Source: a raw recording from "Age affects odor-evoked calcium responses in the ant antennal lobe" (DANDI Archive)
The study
The authors image odour responses in the antennal lobe of living clonal raider ants (Ooceraea biroi), about two weeks old (nurse-like) or two months old (forager-like), given five general odorants, two alarm pheromones or paraffin oil solvent, with odours at 3% or 48%.

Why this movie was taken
It is one of many recordings made to compare odour coding between ages; it was not chosen for what it shows and may be uneventful. A 61-day-old worker receives 48% ethylpyrazine, a general odorant, triggered from 2.4 to 7.4 s. GCaMP6s, in Orco-positive olfactory sensory neurons, reports calcium in their axons in the glomeruli. Two-photon, right antennal lobe; up is lateral, right is anterior. Top row: mean of 4 planes 25-70 µm deep; bottom: mean of 4 planes 85-130 µm deep. Left: fluorescence, contrast set per row. Right: dF/F against the first 3 volumes (dark grey none, brighter a rise, black a fall). 40 volumes, 1.21 s apart, 0 to 47.18 s; 0.385 µm per pixel. Only 8 of 33 planes are used, so some glomeruli are missed. Aligned in x and y only: depth shifts can cause flicker or lobe-wide mottling, and bleaching slow dimming.

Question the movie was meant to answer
Does calcium in the antennal lobe change around the odour presentation and, if so, where, when and in which direction?

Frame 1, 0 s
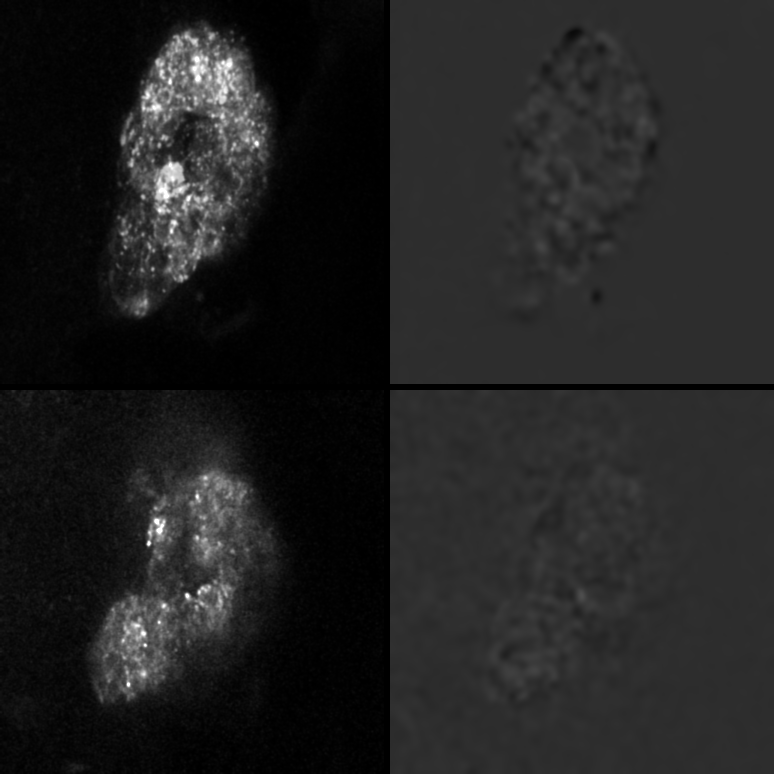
The olfactory sensory neurons of this ant have their cell bodies in the antenna and send axons into the antennal lobe, where axons sharing a receptor generally converge on one glomerulus. In insects, an odorant opens receptor-Orco channels in the dendrites, spikes travel down the axons, and calcium entering the terminals drives transmitter release onto projection neurons and local interneurons. GCaMP6s in the Orco-positive axons therefore reports the lobe's sensory input, not its output. Ethylpyrazine at 48% is a strong stimulus, and the test is which glomeruli it recruits, how long they stay active, and whether any fall below baseline.

The neurons are now at rest, before the odour trigger. Their terminals fill the superficial lobe with speckled resting fluorescence, probably axonal branches and boutons, around a dim core that may hold few labelled axons. One compact patch just posterior and medial to that core is brighter, which could mean more sensor, denser axons or higher resting calcium. Deeper, the terminals form a posteromedial cluster and a more anterolateral one. The dF/F maps show only faint mottling with no glomerulus-shaped rise, as expected because this volume is part of its own baseline; the dark specks at the superficial lobe's edge fit slight movement better than inhibition.

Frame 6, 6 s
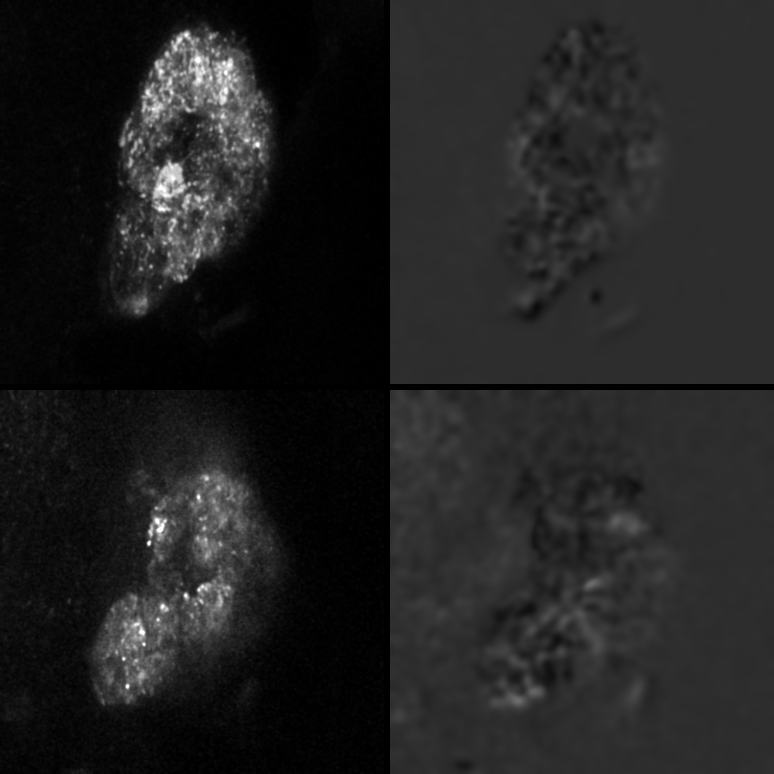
The sensory axons give no clear, lobe-wide calcium response 3.6 s after the trigger began, but one small site is starting to respond. In the anterolateral deep cluster, terminals near the anterior margin now show a compact, roughly glomerulus-sized rise of nearly 20%, at a site that no earlier volume moved by more than about 6%. The superficial lobe shows no matching rise. If the deep rise is real, a few receptor types are probably detecting ethylpyrazine and their spikes are loading the terminals with calcium; the lag could reflect odour travel to the antenna plus GCaMP6s rise time. A single weak volume cannot settle this, so persistence is the test.

The posteromedial deep terminals show paired light and dark streaks instead. Similar pairs appeared there before the trigger and change between volumes, so tissue movement explains them better than excitation beside inhibition. The bright superficial patch keeps its resting signal, with no sign of recruitment.

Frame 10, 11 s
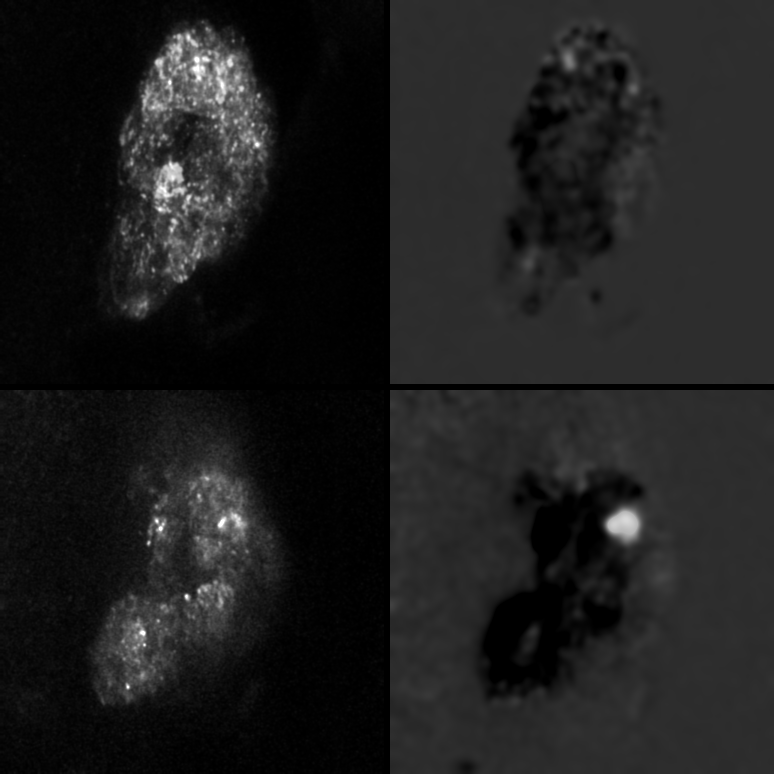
The odour has recruited one glomerulus: the anterolateral deep site suspected at 6 s rose steeply by 7 s, reached about 150% above baseline near 10 s and is still strongly active at 11 s, 3.5 s after the trigger ended. Its terminals also brighten in raw fluorescence, so spikes in axons probably sharing one ethylpyrazine-sensitive receptor are loading them with calcium. The late persistence could reflect delayed odour delivery or clearance, continued firing, or slow GCaMP6s decay.

Around it, most deep terminals dim by roughly 15-30% between 10 and 11 s, sparing the middle of the posteromedial cluster; superficial terminals lose less than a tenth on average, and the active glomerulus slips to about 110% in the same volume. Loss of tonic firing or presynaptic inhibition by GABAergic local neurons, known in flies (PMC4994068), could lower their calcium. The puncta keep their arrangement as they dim, so the tissue has not been wholly replaced by another plane, but a small depth shift or less light reaching the deep planes would also lower everything together. The active glomerulus stands out regardless; the fall remains unresolved until its duration is clear.

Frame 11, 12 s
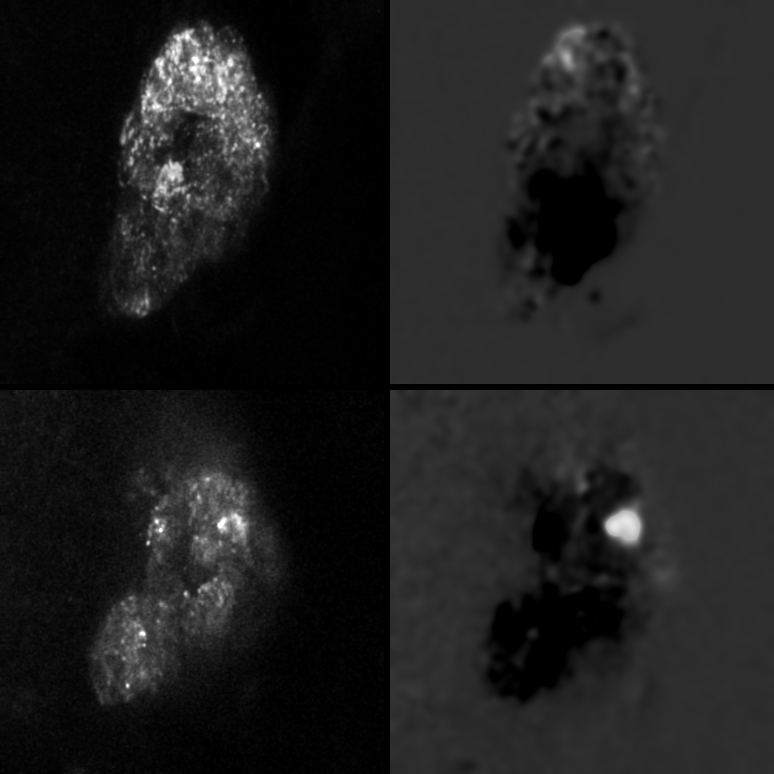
The responding axons keep their calcium high: about 4.7 s after the trigger ended, the anterolateral deep glomerulus has recovered from its 11 s dip to about 150% above baseline, the level it had before the disturbance. The disturbance therefore adds little to its signal so far. Neighbouring terminals do not join it, so strong ethylpyrazine-evoked input remains confined to this one site among the planes shown.

The surrounding fall has moved rather than simply deepened. On the anterior side of the lobe's medial half, superficial terminals lose about half their signal within one volume, while the posteromedial tip loses only about a tenth and lateral terminals return to or slightly above baseline. Deeper, lateral terminals partly recover as the loss spreads through the medial clusters, including much of the middle of the posteromedial one, so its sparing at 11 s was not stable.

Presynaptic inhibition could silence a regional group of axons, and most puncta in the loss keep their arrangement while fading. Yet the medial loss comes with a lateral gain at both depths, and a faint strand outside the lobe fades too, which better fits tissue tilting slightly out of the imaged planes. The bright resting patch, at the border of this loss, dims by about a third and shows no odour response. Inhibition remains possible but unproven.

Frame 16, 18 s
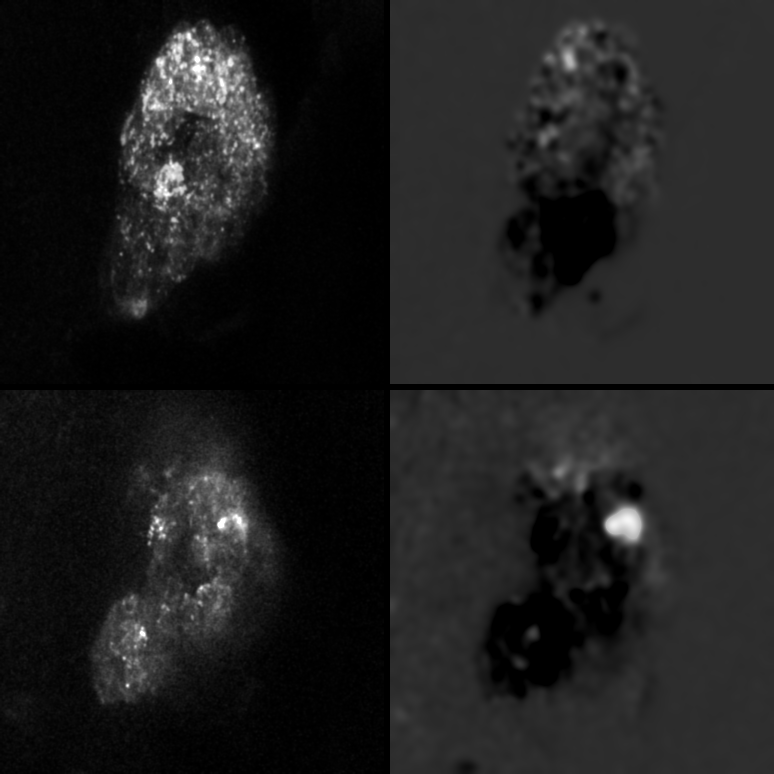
The responding axons are holding their calcium high: the anterolateral glomerulus climbed to about 185% above baseline near 15 s and stands at about 160% at 18 s, 10.7 s after the trigger ended, so it shows no net decay since the trigger. GCaMP6s normally decays within a few seconds once calcium falls, so slow sensor decay alone now looks unlikely. Lingering odour or continued receptor firing could sustain it; in flies, strong odour also keeps presynaptic calcium up after the terminal's voltage has returned to baseline, possibly by release from internal stores (PMC4994068). Its raw signal forms a bright arc, perhaps because sensory terminals concentrate in the glomerular rim, as in honeybees (PMC3807565). No other glomerulus is clearly recruited.

The medial fall has lasted too, so it is more than momentary flicker. The superficial loss retreats slightly at its lateral border to about 16 s, while the deep loss fills the posteromedial cluster at 13 s, partly lifts near its anterior side by 15 s, then returns. That unevenness, with streaky brightening at the deep lateral margin, favours a lasting but unsteady tissue shift, though sustained inhibition beneath it cannot be excluded.

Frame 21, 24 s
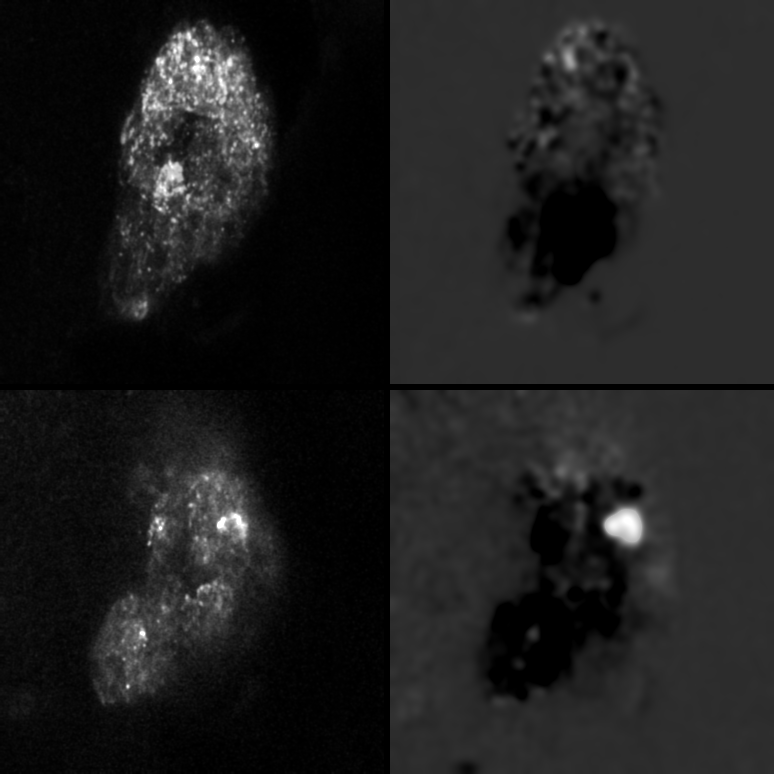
The responding axons show no calcium decay nearly 17 s after the trigger ended: the anterolateral deep glomerulus has crept up from about 160% at 18 s to about 190% above baseline, the highest so far, with a bright raw arc, and no other glomerulus clearly joins it. Lingering odour, continued receptor firing or calcium that outlasts the spikes could each sustain it. A lasting depth shift could also hold a brighter part of this glomerulus in the imaged planes, but the terminals just around it stay within a few per cent of baseline. The rise began before the 10-11 s disturbance, so the response is probably real; only the height of its plateau is a less secure measure of calcium.

The medial terminals stay below baseline at both depths. The superficial loss keeps nearly the same borders, except at 23 s, when it spreads laterally, the speckle changes and a light-dark pair appears at the posteromedial tip; all largely reverse by 24 s. That brief change fits movement. The lasting loss could be a settled new tissue position, though sustained inhibition cannot be excluded.

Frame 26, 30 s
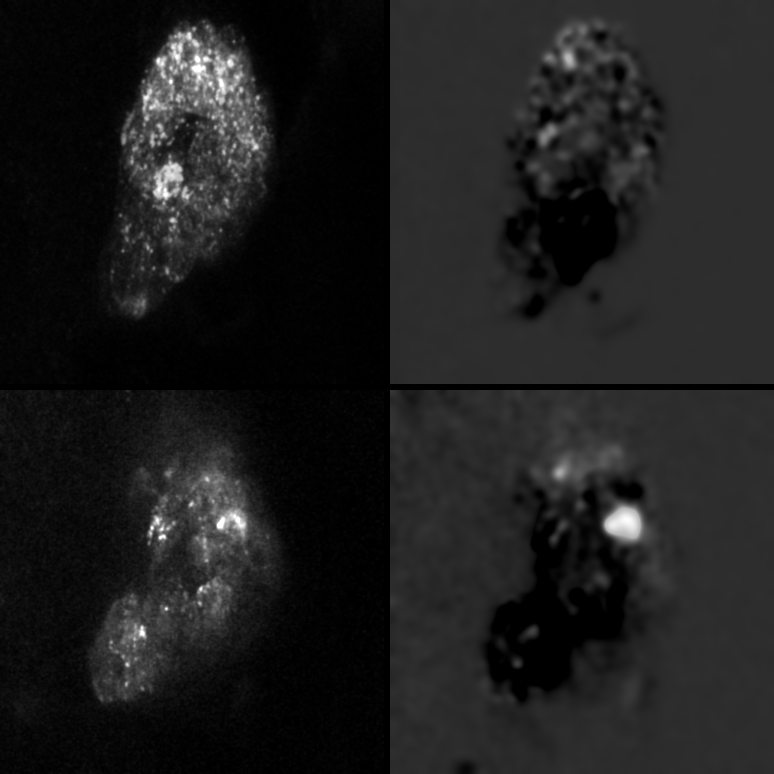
The responding axons still hold high calcium about 23 s after the trigger ended, with only a slight decline: the anterolateral deep glomerulus eases from about 190% at 24 s to about 170% above baseline, keeping its bright raw arc, and no other glomerulus clearly joins it. Its signal also survives a fresh disturbance at 29 s, which modestly favours sustained calcium, from lingering odour, continued firing or slow calcium clearance, over a chance alignment with one plane.

That disturbance looks like tissue movement. From 25 to 28 s the mottling among superficial lateral terminals softens and the medial loss widens a little. Within one volume, bright and dark specks then return, while the deep lateral margin brightens and streaks appear in the cluster below it. These scattered changes do not form new glomerular responses; they fit tissue slipping between nearby positions.

The medial terminals remain below baseline at both depths: deep ones by about 30%, superficial ones by almost half and still slowly dimming. A lasting displacement still explains this best, without excluding inhibition.

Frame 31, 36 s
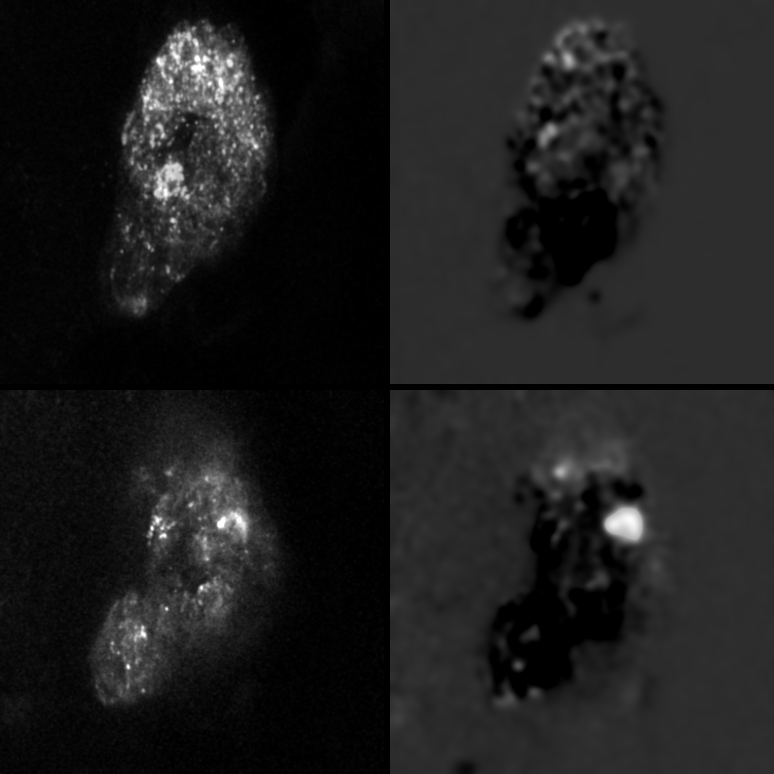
The responding axons still hold high calcium about 29 s after the trigger ended: the anterolateral deep glomerulus stays near 170-175% above baseline from 30 to 36 s, keeps its extent and raw arc, and no second glomerulus joins it. Lingering ethylpyrazine, continued receptor firing or slow clearance of calcium from the terminals could each explain a level this steady.

The tissue around it seems to flick between nearby positions. At 31 s the rise along the deep lateral margin weakens and a short streak appears in the deep cluster, while the superficial mottling softens through 33 s; most of this then reverses. The active glomerulus hardly changes meanwhile, so small movements of this kind do not create its signal, though a settled shift could still inflate it.

The medial terminals stay below baseline at both depths, with only slight lightening at the deep posteromedial tip. A small fall persists just lateral to the active glomerulus; it could be local inhibition or displaced tissue, and calcium imaging alone cannot separate them here.

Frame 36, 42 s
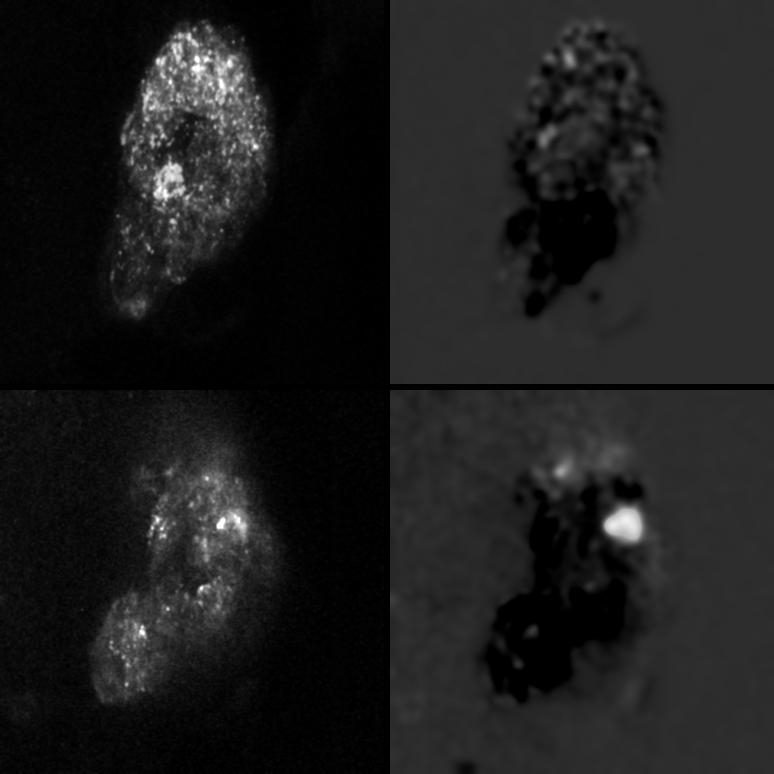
The responding axons have still not returned to rest about 35 s after the trigger ended: the anterolateral deep glomerulus keeps its extent and raw arc at about 160% above baseline, down from about 175% at 36 s, and no other glomerulus joins it. Unresponsive terminals dim by several per cent over the same period, so part of this slow slip may be bleaching rather than falling calcium. Insect olfactory neurons usually adapt to a lasting odour, so a plateau this long is somewhat surprising. Retained ethylpyrazine or calcium that outlasts the spikes could sustain it, and the settled tissue position may add to the apparent rise.

The medial terminals remain below baseline at both depths, with no steady recovery. The lightening I noted at the deep posteromedial tip at 36 s fades by 38 s, returns at 40-41 s and fades again, so it is flicker rather than returning calcium. The superficial mottling likewise softens at 40 s and reverts at 41 s. Such quick reversals fit small tissue movements over a lasting displacement; sustained inhibition remains possible but unproven.

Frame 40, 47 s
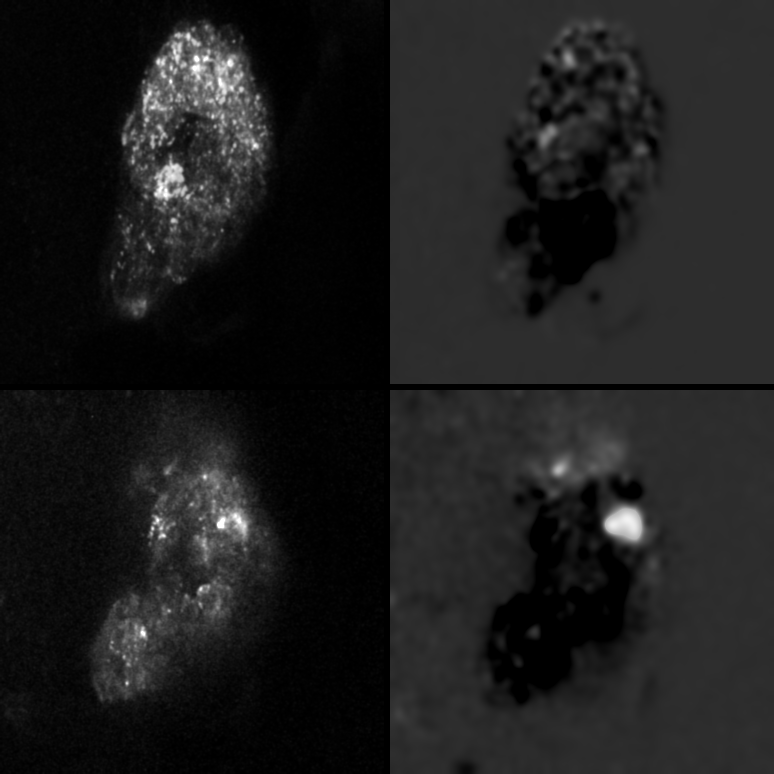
The responding axons end the recording still active: about 40 s after the trigger ended, the anterolateral deep glomerulus stands near 165-170% above baseline with its bright raw arc, and no second glomerulus has joined it. It dips to about 145% at 45-46 s, as the tissue around it changes, and recovers at 47 s. Ethylpyrazine therefore most likely recruits one glomerulus among the planes shown, beginning before the lobe-wide disturbance. Its failure to return to baseline could reflect retained odour, continued firing, slow calcium clearance or, in part, a settled tissue shift, so how long the axons actually fire stays uncertain.

Around it, the deep medial terminals darken further through 46 s as the rise along the deep lateral margin fades and the superficial mottling softens; all three largely reverse by 47 s. Local neurons could in principle modulate many axons together, but a reversal within one volume at both depths better fits movement between two nearby positions. The medial fall never recovers, so displacement remains its likelier cause, with inhibition neither shown nor excluded.

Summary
In the ant antennal lobe, axons of olfactory sensory neurons sharing a receptor generally converge on one glomerulus, so their GCaMP6s signal reports odour input. At rest (0 s), the terminals show speckled baseline fluorescence and no glomerulus-shaped rise. After the 2.4-7.4 s ethylpyrazine trigger, one anterolateral glomerulus in the deep planes begins to respond at about 6 s (nearly 20%), rises steeply by 7 s and reaches about 150% near 10 s. Its axons probably fire because their receptor detects ethylpyrazine. The signal peaks near 190% at about 24 s and is still about 165-170% at 47 s, and no second glomerulus clearly joins it.

From 10-11 s many other terminals dim. By 12 s the loss is mainly medial at both depths and it never recovers, while lateral terminals brighten slightly and later become mottled. The puncta first dim without being rearranged, so inhibition cannot be excluded. Medial loss paired with lateral gain, fading of a strand outside the lobe, and later partial reversals within single volumes favour a lasting small tilt with smaller movements on top.

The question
Yes: calcium rises in one anterolateral deep glomerulus, starting at about 6 s, during the trigger. The 7-10 s volumes are the best evidence, because they precede the broad disturbance; the 11, 24, 36 and 47 s frames show persistence in both dF/F and raw fluorescence. Terminals elsewhere, chiefly medial, fall from 10-12 s onward, but movement explains this somewhat better than a calcium decrease. Other recordings help. A second 61-day-old ant given the same odour shows one glomerulus in a similar place with nearly the same onset and plateau, and no abrupt lobe-wide fall. A third shows two responding sites in the planes shown, one starting by 7 s and one rising more slowly. This ant's own recording with an alarm pheromone shows no comparable rise at this site, which argues against airflow or solvent alone, although that recording is disturbed by movement and no solvent trial was compared. One trial with 8 of 33 planes cannot show that this glomerulus responds alone, and any true inhibition stays unresolved.

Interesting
1. The responding axons hold calcium for about 40 s after the trigger ends. Retained odour, weakly adapting receptors or calcium released from internal stores could explain this; in flies, strong odour keeps presynaptic calcium high after the terminal's voltage has recovered (PMC4994068). A shifted plane is a weaker explanation, because the signal matched its earlier level just after the disturbance and another ant shows a similar plateau without one. In this ant, a weaker response to an alarm pheromone at a different site returned to baseline by about 30 s, so persistence is not universal here. I am confident of the persistent signal, not its cause. Measuring odour at the antenna, recording for longer and imaging terminal voltage would help.

2. The lobe-wide disturbance begins about 3 s after the trigger ends. The odour might provoke body or brain movement, or local neurons might suppress axon terminals. Movement is likelier; two other ants given this odour show no such abrupt fall, and this ant's other recordings contain jumps at other times, so a link to the odour is only a guess. Solvent repeats, video of the ant, a structural marker with full-depth registration, and GABA receptor blockers could separate these.

3. The responding glomerulus forms a bright arc in raw fluorescence. Sensory terminals may concentrate in its rim, as in most honeybee glomeruli (PMC3807565), or only some axons may be strongly active. A nearly closed ring in another ant's responding glomerulus supports the rim. Finer optical sections and synaptic staining of the same glomerulus would test it.

